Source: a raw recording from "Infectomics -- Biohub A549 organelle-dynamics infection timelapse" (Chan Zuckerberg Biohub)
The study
Live A549 human lung adenocarcinoma cells carrying a fluorescent reporter are filmed in 3D over time on Mantis, a label-free and light-sheet microscope, uninfected or infected with Zika or dengue virus. With this marker there are 12 uninfected, 6 Zika and 12 dengue fields.

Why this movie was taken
It is one field of a systematic collection of reporter behaviour during infection, not chosen for any event. Top panel: fluorescence, green = G3BP1 (cytosolic; gathers in stress granules), magenta = mCherry viral infection sensor. From general knowledge, not the record, such sensors are anchored in the endoplasmic reticulum and move into the nucleus once cut by the viral protease. Bottom panel: label-free phase, same field, one plane. 44 frames, 27.6 min apart, 4 to 23.8 h after infection (taking the archive's time as the first frame); virus was added before filming. 0.183 µm per pixel. Fluorescence is a projection that may miss part of the cells' depth, shown at gamma 0.7 with fixed contrast; the brightest parts can saturate. Bleaching, drift and focus are uncorrected. Fields from one well may overlap.

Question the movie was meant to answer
Do the distributions of G3BP1 and the sensor, and the cells' appearance, change over this period, and if so when and in which cells?

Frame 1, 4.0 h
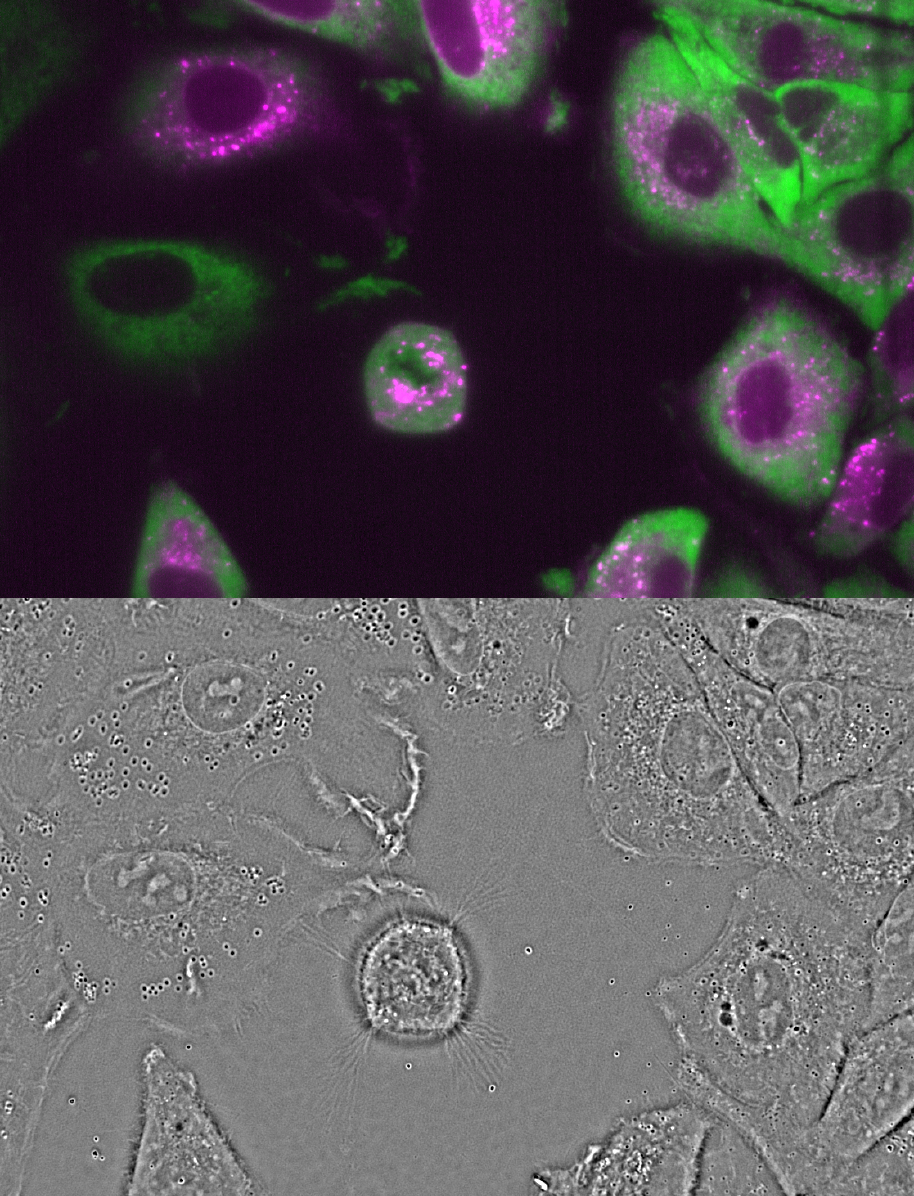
These A549 cells report on two sides of an infection: the host's stress response and the virus's protease. G3BP1 normally stays dispersed in the cytosol. When translation initiation stalls, it binds the released mRNA and condenses into stress granules, although work on other cells shows that flaviviruses often suppress this. Dengue translates its genome at the endoplasmic reticulum, and NS2B-NS3 cuts the polyprotein there. That protease should also free the sensor to enter the nucleus, so the movie asks which cells make active protease, when, and whether G3BP1 reorganises.

At 4 h no cell shows clear stress granules: G3BP1 is smooth in the cytoplasm and excluded from nuclei. The sensor sits mostly in perinuclear puncta, perhaps ER-derived or lysosomal accumulations. Several nuclei already carry a moderate sensor haze, probably baseline signal or leakage this early, so later entry must be judged against each cell's own start. Expression also varies, and one spread cell on the sparse side has almost no detectable sensor, so it could be infected without reporting it.

Most cells are flat, with intact nuclei and nucleoli; some hold many round granules, probably lipid droplets. The isolated round cell, tethered by retraction fibres, is probably in mitosis: its G3BP1 surrounds an irregular central exclusion, as condensed chromosomes would produce. Rounding before death remains possible.

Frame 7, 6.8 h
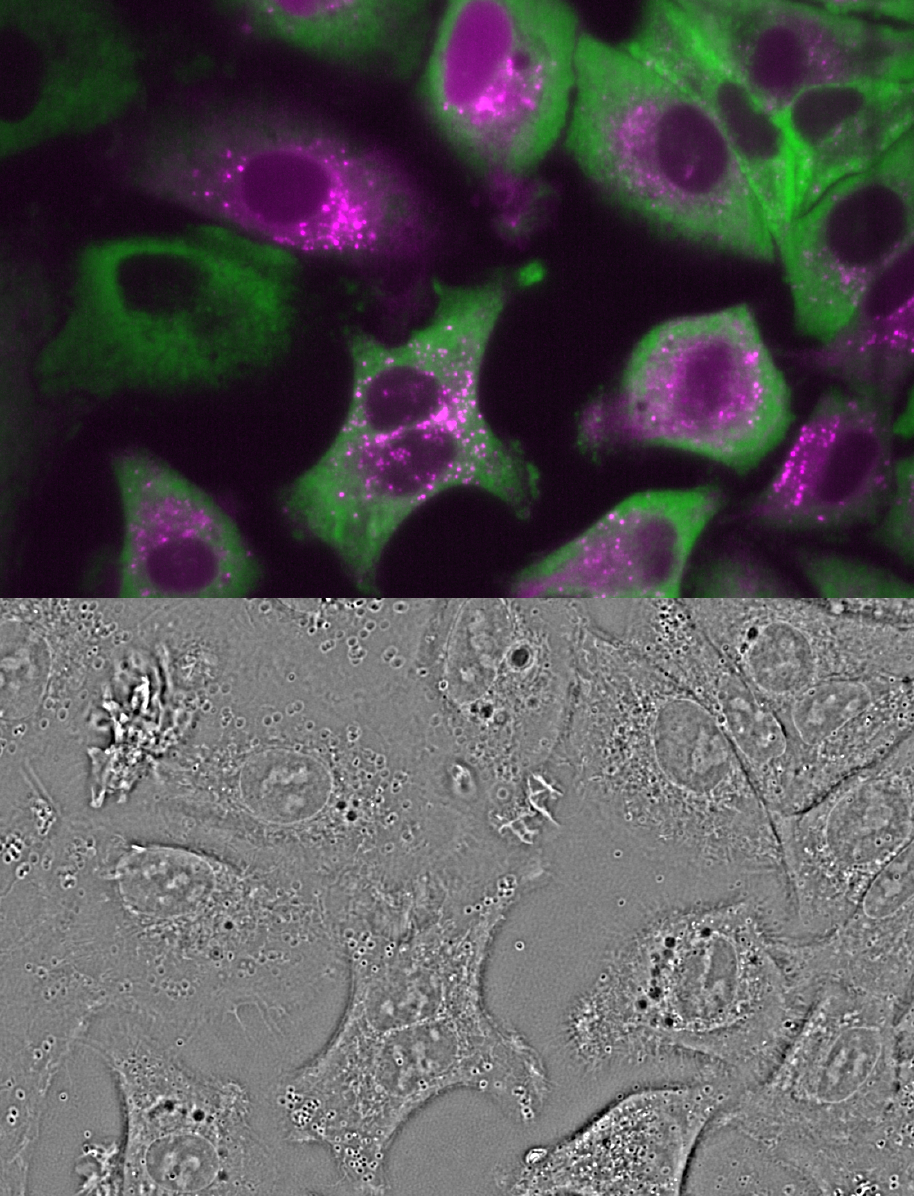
The rounded cell was in mitosis, which settles the earlier doubt about death: by 4.5 h it has split into two daughters whose re-forming nuclei exclude G3BP1. They push out blebbed ends and re-spread within about an hour, as the cortex softens and adhesions return. A thin bridge still links them at 5.8 h, then they draw together. By 6.8 h their nuclei lie side by side in apparently continuous cytoplasm with no clear boundary. The bridge may have regressed before abscission, leaving one binucleate cell, but closely pressed or overlapping daughters could look the same. Nothing ties this to dengue.

G3BP1 stays smooth, so division and re-spreading brought no visible stress granules. The daughters' sensor remains mostly in puncta, many now gathered between the nuclei, which stay comparatively dim. Other cells migrate and ruffle. The nucleus that was already brightest at 4 h begins to gain sensor: its level is flat until about 4.9 h, then climbs by roughly 40% to 6.3–6.8 h, while the square cell and the large cell bordering the crowd stay level. That may be the first trace of protease activity, but it is small and in one cell. Unchanged nuclei elsewhere do not exclude early infection.

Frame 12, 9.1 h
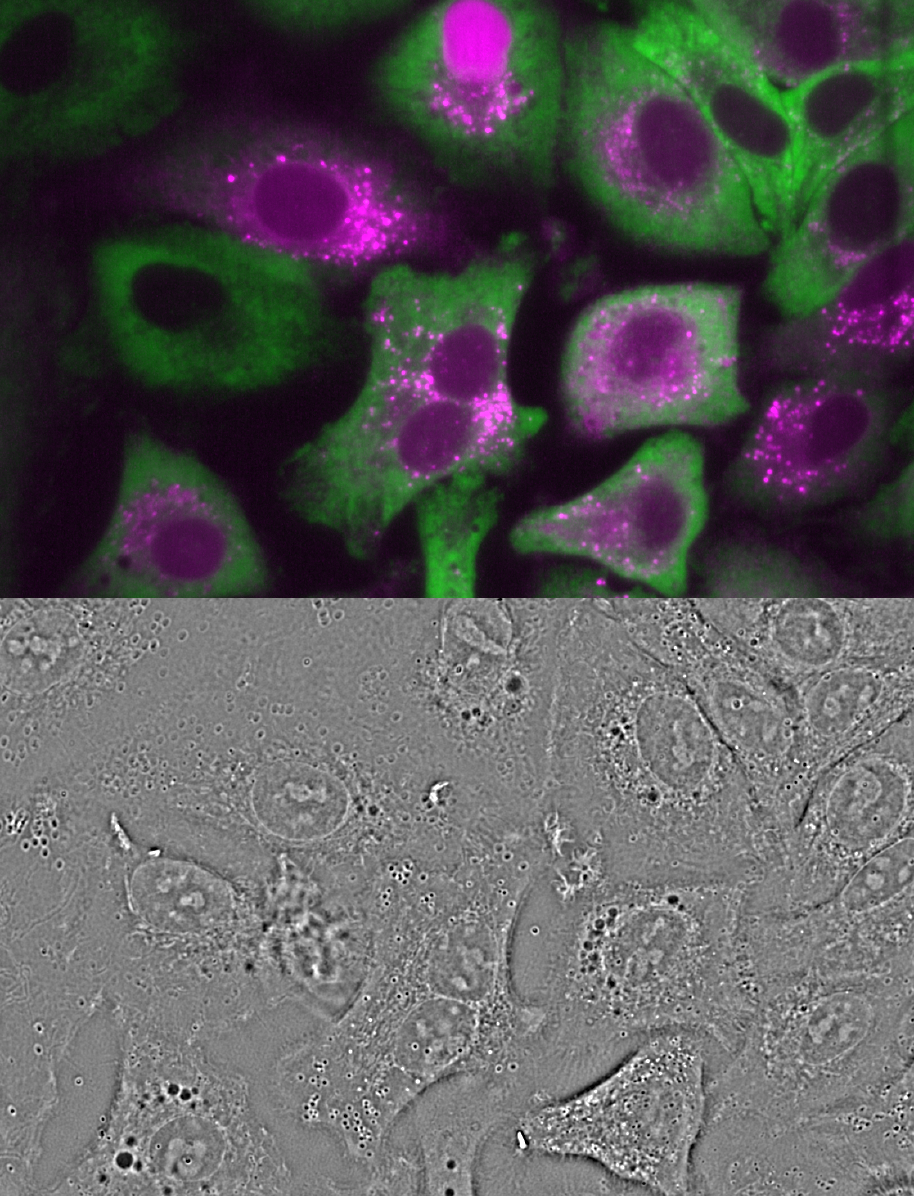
One cell now pulls away from the rest: the nucleus that was already brightest at 4 h gains sensor signal steadily, nearly tripling from 6.8 to 9.1 h, and now looks close to saturation. Cleaved reporter entering the nucleus would do this, making it the first candidate for dengue protease activity. Its high starting level, together with a nucleus that has become more compact and may be thicker, means concentration or leakage of the reporter could contribute. Its puncta persist beside the nucleus and its G3BP1 stays smooth, so any protease activity comes without visible stress granules.

The daughters' two nuclei still share continuous cytoplasm, with sensor puncta gathering between them on one side, perhaps around the centrosomes. This strengthens the case for one binucleate cell. Their nuclear sensor rises from a low level, by half to double. Import resuming after mitosis could contribute, but in an uninfected field daughter nuclei stay dim for two hours after division, so early reporter release is also possible. A neighbour extends a broad, G3BP1-rich protrusion toward this cell from 8.6 h. Elsewhere nuclear sensor shows no comparable climb, and no cell forms stress granules.

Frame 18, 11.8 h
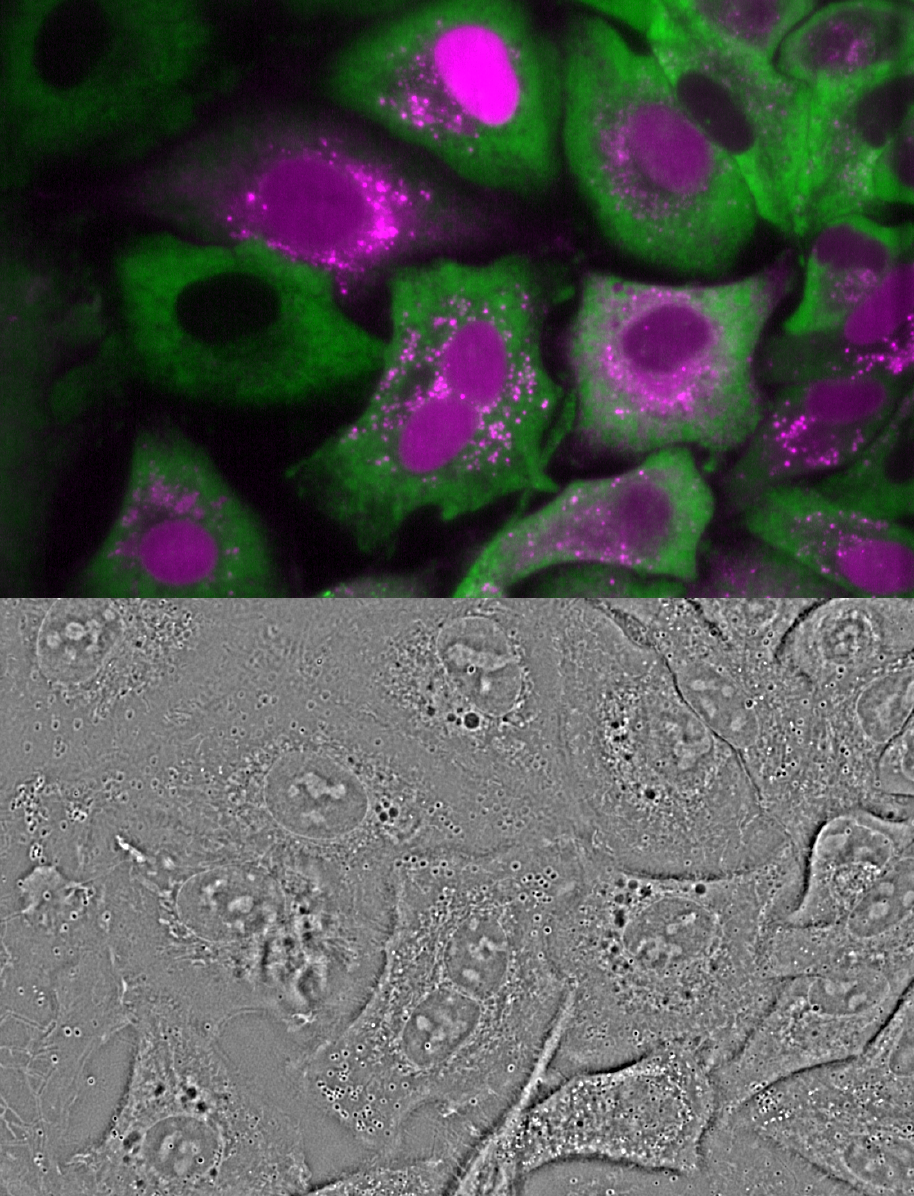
Nuclear sensor is now rising in several cells, not just the first candidate. From 9.1 to 11.8 h it roughly doubles in both daughter nuclei, in the cell at the lower left and in the large cell bordering the crowded group, and it rises by about half in the spread, G3BP1-poor cell. The square cell and its triangular neighbour show no comparable rise and the sensor-poor nuclei stay dark, so a uniform brightness shift is unlikely. Two uninfected fields show no such net gain in bright nuclei between about 7 and 12 h. Early dengue protease cleavage fits best: in another cell line a similar ER-anchored reporter entered nuclei from about 8 h of dengue infection and not in uninfected cells (PMC9640912). The daughters' continued rise makes post-mitotic import alone a less complete explanation.

The first candidate's nucleus stays near saturation while its outline broadens and the cell spreads, which weakens nuclear compaction as the cause. In the daughters, sensor puncta disperse from their cluster to surround both nuclei.

A cell at the crowded edge rounds and probably divides: paired round bodies appear at 10.0 h and separate, then re-spread, so proliferation continues. G3BP1 stays smooth, with no clear stress granules.

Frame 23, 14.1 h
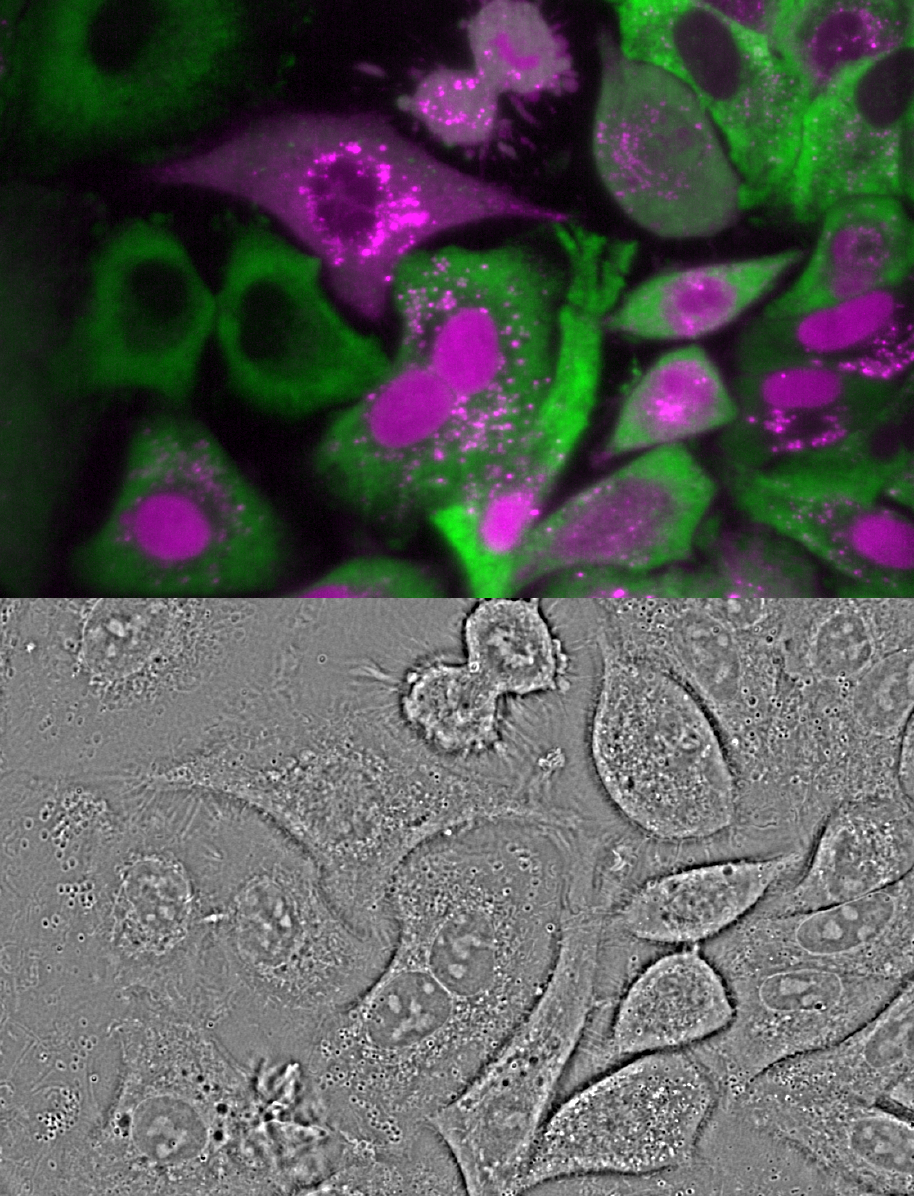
A cluster of cells enters mitosis, and this tests what the nuclear sensor is. In the first candidate the near-saturated nuclear pool floods the cytoplasm by 13.7 h, as nuclear envelope breakdown would allow, and by 14.1 h the cell is cleaving into two blebbing halves. The large cell bordering the crowd and the spread, G3BP1-poor cell lose their nuclear pools the same way at 14.1 h. Such rapid mixing suggests that this pool is soluble rather than membrane-anchored. Cleaved reporter fits, but so does any other soluble form. The drop therefore doesn't mean protease activity stopped, and if the first candidate is infected, it can still divide.

The sensor-poor cell and the square cell also divide. The square cell's daughters have brighter nuclei, but they are compact and newly re-formed, so this is weak evidence for cleavage.

Nuclear sensor still climbs in the non-dividing binucleate and lower-left cells. A G3BP1-rich cell with a bright sensor nucleus migrates in alongside the binucleate cell. Stress granules remain absent, even through mitosis.

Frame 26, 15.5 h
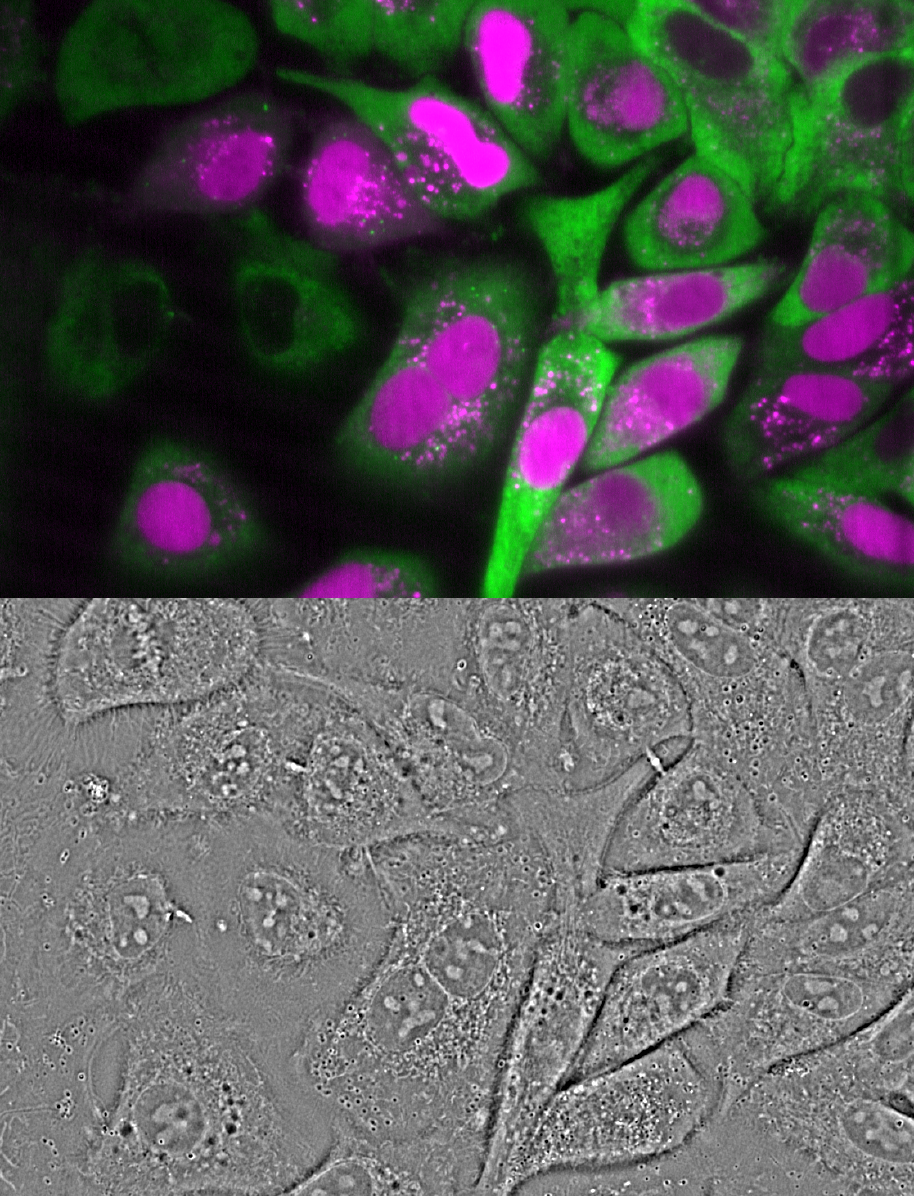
The divisions finish and the daughters rebuild nuclei that pull the sensor back in. The first candidate's two daughters re-spread with near-saturated nuclei by 14.6 h, under half an hour after cleavage. The G3BP1-poor cell aligns its chromosomes at 14.6 h and splits by 15.1 h; its daughters' nuclei fill with sensor by 15.5 h. The large cell's daughters refill similarly while still joined by a bridge. This fast, concentrated return suggests active import of an already soluble pool, as cleaved reporter would show, so post-mitotic brightening needs no new cleavage. Compact new nuclei probably add to it, and none of this proves that dengue protease released the sensor.

The spread, sensor-poor cell at the sparse edge now shows a metaphase plate and G3BP1 across its former nuclear region, so proliferation continues.

G3BP1 fades in several thin cells at 15.5 h, but phase shows them still spread, so a depth shift is likelier than loss. No clear stress granules form; a few tiny specks in the binucleate cell are too sparse to count.

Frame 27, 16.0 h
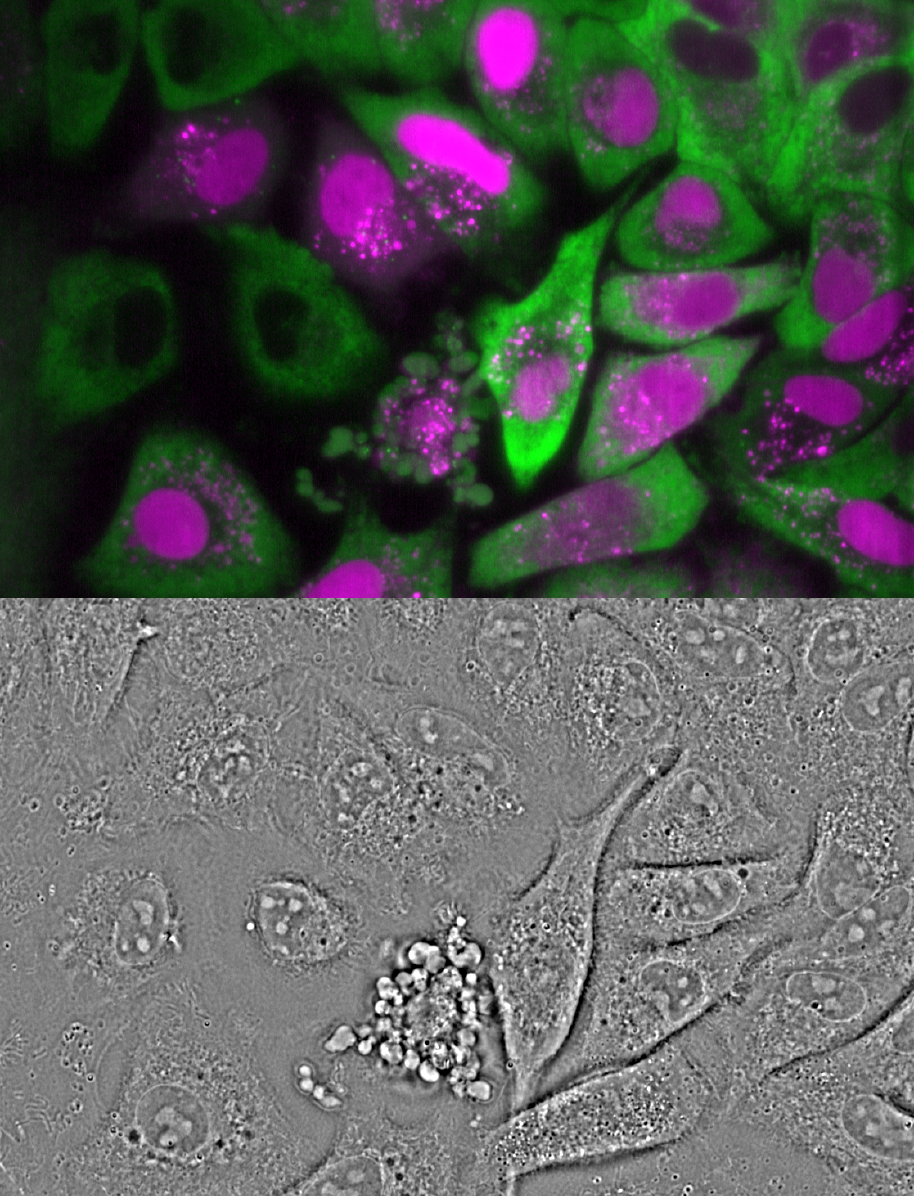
The binucleate cell dies abruptly. At 15.5 h it was spread with two intact nuclei; by 16.0 h it has collapsed into a core surrounded by rounded blebs and some separated fragments, as actomyosin contraction during apoptosis would produce. G3BP1 remains in the blebs, so many are still sealed, arguing against immediate lysis. Both smooth nuclear sensor pools are gone, while puncta crowd the core: soluble sensor probably escaped failing nuclei, but the membrane-associated or vesicular fraction stayed. Dengue could have triggered this, as could the failed division or imaging stress. No stress granules clearly preceded it; its few G3BP1 specks remain too sparse to judge.

The G3BP1-rich neighbour survives, shortens its lower tail and broadens, while its nuclear sensor falls sharply. Export, leakage or a depth change could explain that.

The sensor-poor metaphase cell has split into two daughters with dark nuclei, so re-forming nuclei brighten only when sensor is present. G3BP1 recovers in the thin sparse-side cells, supporting the earlier depth-shift reading.

